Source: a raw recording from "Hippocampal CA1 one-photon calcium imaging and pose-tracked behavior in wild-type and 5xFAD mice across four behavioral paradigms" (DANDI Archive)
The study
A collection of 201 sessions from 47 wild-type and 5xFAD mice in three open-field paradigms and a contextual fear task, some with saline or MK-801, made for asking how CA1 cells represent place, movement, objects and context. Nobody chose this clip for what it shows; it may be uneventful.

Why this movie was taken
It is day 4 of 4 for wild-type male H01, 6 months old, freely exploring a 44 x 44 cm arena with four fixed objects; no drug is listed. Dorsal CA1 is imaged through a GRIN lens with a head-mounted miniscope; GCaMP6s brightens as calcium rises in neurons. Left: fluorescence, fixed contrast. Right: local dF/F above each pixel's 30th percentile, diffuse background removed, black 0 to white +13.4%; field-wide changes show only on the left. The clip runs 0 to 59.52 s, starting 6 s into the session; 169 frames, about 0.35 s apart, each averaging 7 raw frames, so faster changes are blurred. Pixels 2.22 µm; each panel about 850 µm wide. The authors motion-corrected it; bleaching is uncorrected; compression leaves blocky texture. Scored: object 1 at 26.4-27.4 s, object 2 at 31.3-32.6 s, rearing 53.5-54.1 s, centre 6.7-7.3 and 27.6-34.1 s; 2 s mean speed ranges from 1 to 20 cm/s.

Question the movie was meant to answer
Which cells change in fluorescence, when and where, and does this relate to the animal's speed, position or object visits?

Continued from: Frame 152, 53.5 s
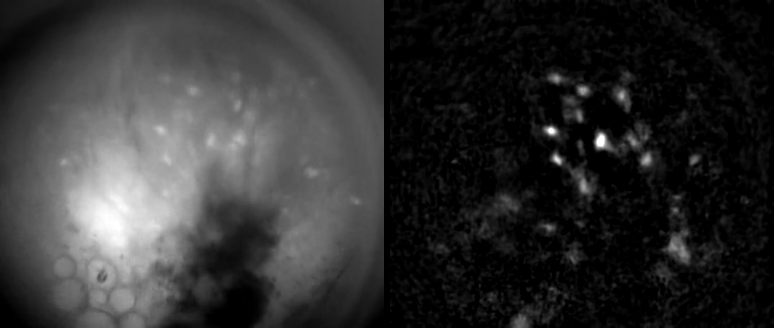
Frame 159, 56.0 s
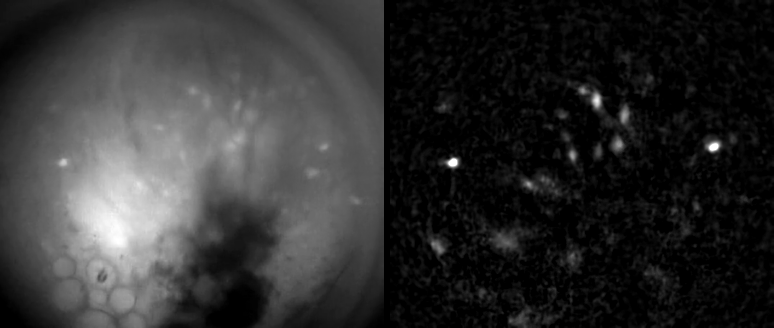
CA1 lets the upper group decay through the rear (53.5-54.1 s), recruits one neuron during it, then shifts strong activity to both rims afterwards. The upper cells, including the middle one at the ceiling, dim in place over one to two seconds, a plausible GCaMP6s decay, so they began before the rear and most did not sustain firing through it. Below them, one neuron jumps from near baseline by 53.9 s, stays strong to 54.6 s and fades by 55.3 s. Its burst coincides with rearing, but position could explain it as well.

The rim neuron on the round bodies' side, decaying since before the rear, reaches its low level at 54.2-54.6 s and fires again by 54.9 s. A constantly bright cell on the opposite rim keeps its contrast throughout, so a pause in firing explains the gap better than defocus, though it began too early to be caused by the rear. A neuron toward the opposite rim starts rising at 55.3 s, reaches the ceiling by 55.6 s and holds, in raw fluorescence too; it lies where the bright cell of 1.4 and 13.5 s lay. Above the dark area, a few weaker neurons emerge at 55.6 s and another by 56.0 s, again staggered. The mouse is back at about 11 cm/s by the wall.

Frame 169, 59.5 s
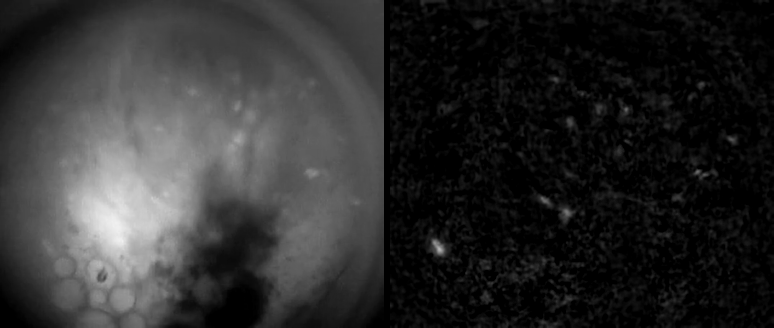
CA1 passes activity from the opposite rim to the dark area's upper side, then falls nearly quiet. As the opposite-rim neuron fades over about a second, an elongated neuron above the dark area reaches the display ceiling by 56.7 s. The same two places lit in the same order, about a second apart, at 13.5-14.2 s, so part of an earlier sequence recurs, perhaps on a similar stretch of wall. Four closely packed sources below rise nearly together. They diverge by 57.0 s and the lowest outlasts the others to 57.7 s, which fits shared input followed by separate firing.

By 57.7 s a neuron farther up takes over. One beside the round bodies then peaks at 58.5-58.8 s, and a central pair flares at 58.8 s; all three cells are now weaker. The rim neuron on the round bodies' side halves in raw fluorescence in about a second from 56.7 s, an ordinary decay, as the mouse slows from about 12 to 4 cm/s and enters a corner (58.2 s).

Across the minute, brief bursts rotate among scattered cells, while the field's overall brightness and the amount of activity tend to rise with running speed. Single visits leave object and place tuning unresolved.

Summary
CA1 pyramidal neurons fire in brief bursts, each commonly tied to one part of an arena, while inhibition keeps few active at once. Spikes admit calcium, and GCaMP6s reports it; clear bursts here lost half their signal in about a second. Over this minute, the active set turned over every few seconds. Neurons beside the dark area fired in turn at 7-8 s, an intense burst came above it at 36.1 s, and an edge neuron fired at 44.3 s and again at 46.4 s. Closely packed groups sometimes rose together and then diverged (28.3, 38.3, 56.7 s). CA1 was quiet while the mouse nearly stopped (18-24 s), during object 2 contact and at 59.5 s.

Image displacement was small, under about 2 µm, so it leaves edges such as the round bodies' outlines at 46.1 s but does not create soma-sized bursts. A constantly bright cell on the opposite rim kept its contrast while the rim neuron on the round bodies' side came and went, so that neuron's changes are mostly real calcium changes.

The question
Partly. The movie shows which cells change and when: compare the different sets at 0.0, 18.4, 36.1 and 46.1 s. Speed has the clearest relation. In 2 s averages the broad raw glow rose with speed (rank correlation 0.77) and the area of active signal less so (0.44); both exceeded every time-shifted comparison. The glow relation also held in this mouse on day 2 and in two other mice, but neuropil calcium, blood flow and tissue movement could each produce it. The rim neuron on the round bodies' side fired mainly during faster movement (0.64), as some CA1 pyramidal cells do (PMC6989659), yet this was weak on day 2 (0.32), so it is not an established speed cell. One neuron fired mainly while the mouse was slow (19.8-24.8 s).

Object and place tuning remain open. One central neuron peaked at 31.9 s during object 2 contact, and another from 53.9 s during the rear, but each event happened once. Activity before object 1 largely faded by 26.9 s, and sets changed within the long centre stay (27.6-34.1 s), so neither contact nor being in the centre held one set active. Only zones and 2 s speeds are recorded here, not the path needed for place fields.

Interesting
1. Groups recurred. The pattern at 6.7 s returned at 16.3 s, that at 43.6 s at 47.5 s, and two neurons fired in the same order at 13.5-14.2 s and 55.6-56.7 s. Revisited places would explain this; so could linked ensembles. Confidence is high that the same places lit up, low for cause. Test against the mouse's path.

2. About eight closely packed neurons were raised together by 38.3 s, several rising within 0.7 s, at only 3-4 cm/s, then diverged. Shared input, perhaps ripple-associated reactivation, is possible. Confidence is moderate for co-activation, low for cause. Test synchrony against shuffled, neuropil-corrected traces and hippocampal field potentials.

3. The rim neuron fell silent around the rear (54.2-54.6 s), then fired again by 54.9 s. Its decline began before the rear, so a pause in firing unrelated to rearing is likelier than defocus; confidence is moderate. Compare many rears, with a calcium-insensitive reference fluorophore.

